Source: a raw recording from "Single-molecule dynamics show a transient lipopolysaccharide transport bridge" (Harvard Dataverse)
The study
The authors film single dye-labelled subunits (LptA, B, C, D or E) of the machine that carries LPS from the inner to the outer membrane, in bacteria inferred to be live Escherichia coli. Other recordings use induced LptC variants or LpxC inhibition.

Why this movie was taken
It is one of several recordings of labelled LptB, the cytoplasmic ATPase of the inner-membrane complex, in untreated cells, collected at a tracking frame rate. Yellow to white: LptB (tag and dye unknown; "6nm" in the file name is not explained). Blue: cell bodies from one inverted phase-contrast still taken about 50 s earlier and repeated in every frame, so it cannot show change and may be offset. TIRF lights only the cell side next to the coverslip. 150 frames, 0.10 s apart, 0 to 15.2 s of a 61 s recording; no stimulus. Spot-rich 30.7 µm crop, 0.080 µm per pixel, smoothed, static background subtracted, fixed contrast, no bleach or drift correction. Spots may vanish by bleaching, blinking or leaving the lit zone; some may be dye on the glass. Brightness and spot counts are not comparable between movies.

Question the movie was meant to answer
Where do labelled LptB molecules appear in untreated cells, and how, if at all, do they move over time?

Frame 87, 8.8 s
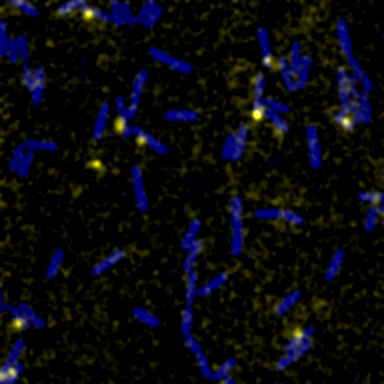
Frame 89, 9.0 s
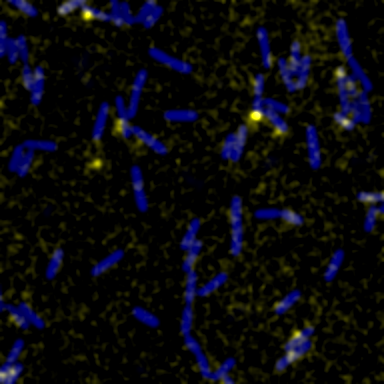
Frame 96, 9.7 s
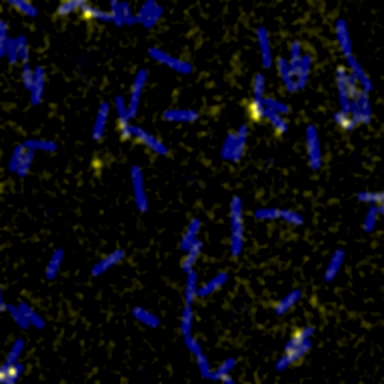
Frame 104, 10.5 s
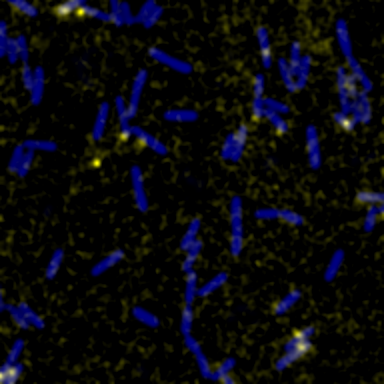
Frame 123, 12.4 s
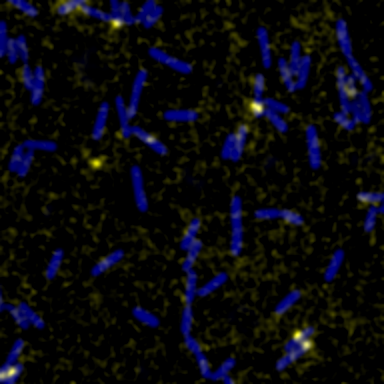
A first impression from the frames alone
Mobile LptB is captured and stays held for nearly 4 s. A second LptB signal moves along its cell toward the upper end of the cluster between about 9 and 11.3 s, then stops about 1 µm from the already held molecule and stays to the end with scatter like the off-cell spot. This is the clearest passage from moving to held in the movie. A wandering complex completing its bridge would do this, and a held partner nearby would fit a region rich in outer-membrane docking sites (inference). The track nearly fades at 9.9-10.1 s, so identity across that gap is uncertain, and the stop lies near the cell edge, which could trap it.

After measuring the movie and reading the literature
A wandering LptB spot stops and stays put
In a living bacterium, one glowing LptB spot (part of the pump that sends LPS to the cell surface) moved about 1.3 micrometres along the cell, then stopped near the cell's end and stayed for at least 4 seconds; why it stopped is not known.

LPS reaches the bacterial surface through a protein bridge powered at the inner membrane by LptB. An LptB that moves and then stops could be a pump joining a bridge. The motion is confirmed for one spot in one cell; the cause is untested. No bridge partner is labelled, the supplied clip ends before any release, and no unrelated inner-membrane protein is available as a control.

What is seen: the spot appears at frames 86-88, lingers, advances along the cell, and stays at one place from frame 110 to 150. It travels 1.33 µm and is then held for at least 4.1 s. Mean-square displacement climbs before the stop and is flat after it. None of 2000 permutations matched the change point, and none of 20,000 simulated diffusing tracks at each speed stayed so tight. That model lacks a curved or sticky pole.

Some measurements run against a tidy reading. The held spot is broader and brighter than other static spots, and a 20% rise in brightness is not excluded. More than one dye, cell haze or residual motion could explain it. At frames 98-99 it is dim but still fitted, so a swap is unlikely rather than excluded. The stop is about 0.5 µm from the pole tip. The held neighbour appears to lie in a different cell, so it says nothing about docking sites here.

Repeats are few. In four LptB movies 3 of 157 tracks were kept as move-then-hold: this one, a long one in 026 with a possible hand-off, and a short, looser one in 022. Absence in 32 LptD and 89 LptC tracks is uninformative at that rate. Held windows make up 51-65% for LptB, 92% for LptD and 12% for LptC. LptD fits an anchor; low LptC does not fit the bridge reading, though gain, strain and glass-bound dye differ or are unknown.

Processing: smoothing and enlargement blur spots but cannot make one travel and stop; the raw steps exceed the scatter of static spots. The crop was chosen as spot-rich and shows 15 of 61 s, so it biases counts and truncates the hold. The flat projection hides depth, so slow movement around the polar cap may be understated.

A switch of one particle is about 85% likely; bridge completion about 45%, by inference. The source paper could not be opened, but its title announces a transient bridge. The nearest paper opened, on confined TonB (PMC5147803), shows restricted motion in another machine. What remains is one example of what the study set out to measure.

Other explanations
1. Polar or edge trapping, 0.2. For: stop about 0.5 µm from the pole tip. Against: 0.34 µm inside the outline; plain confinement in a flat strip end fails. A sticky or curved pole was not modelled.
2. Binding another partner or a misassembled complex, 0.2. Not separable here; the low LptC held fraction leaves room for it.
3. Swap: the mobile dye goes dark as a static one lights, 0.1. For: no identity label; dim frames 98-99; a possible 20% brightness rise; two lobes in the 026 repeat. Against: fitted in every frame; the last step, about 0.28 µm, is an ordinary step size.
4. Glass-stuck dye or dead cell, 0.05. Against: travels within a cell outline first.
5. Shared docking-rich region with the held neighbour, below 0.05. Against: the outlines put the two in different cells; they come from a still taken 50 s earlier.

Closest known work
Nearest opened: PMC5147803 (passages): TonB, an inner-membrane protein that engages outer-membrane partners, is confined within about 0.27 µm in single-molecule tracking. Same: restricted motion of such a protein. Differs: another machine; passages read describe no switch within one track.
PMC12498426 (opened): cites the source for LPS-dependent bridge lifetime; NMR, no tracking.
PMC11458178 (opened): cites the source for transport; EPR, no tracking.
PMC8727689 (opened): blocking LPS synthesis destabilises LptA and LptD; biochemistry.
PMC10794137 (opened, keywords unmatched): antibiotic trapping LPS in its transporter.
PMC10842706 (source): could not be opened.
What is left as new: at most one worked example of a mobile-to-held passage of LptB within one track, in a study whose subject is that transition.

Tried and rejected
Stage drift: upper spot shifts under 0.1 µm. Blue channel: identical in all frames. Loss of the spot at 9.9-10.1 s: dim, not lost. Shared cell with the upper spot: not supported by the outline. Flagged tracks not kept: LptD (bright wobbling off-cell object, dim track), 023 (wobble of a bright object), main (148,140) (hold scatter about 0.10 µm), main (255,82), 026 (370,79) and (313,279), 022 (236,214). 022 (57,268) was flagged but not inspected. Held-to-mobile flags were about as common (9 in LptB tracks) and were not verified. First off-cell fit used wrong coordinates, redone at (96,163). One tracker run failed part-way on the grey movie; fractions come from a check.

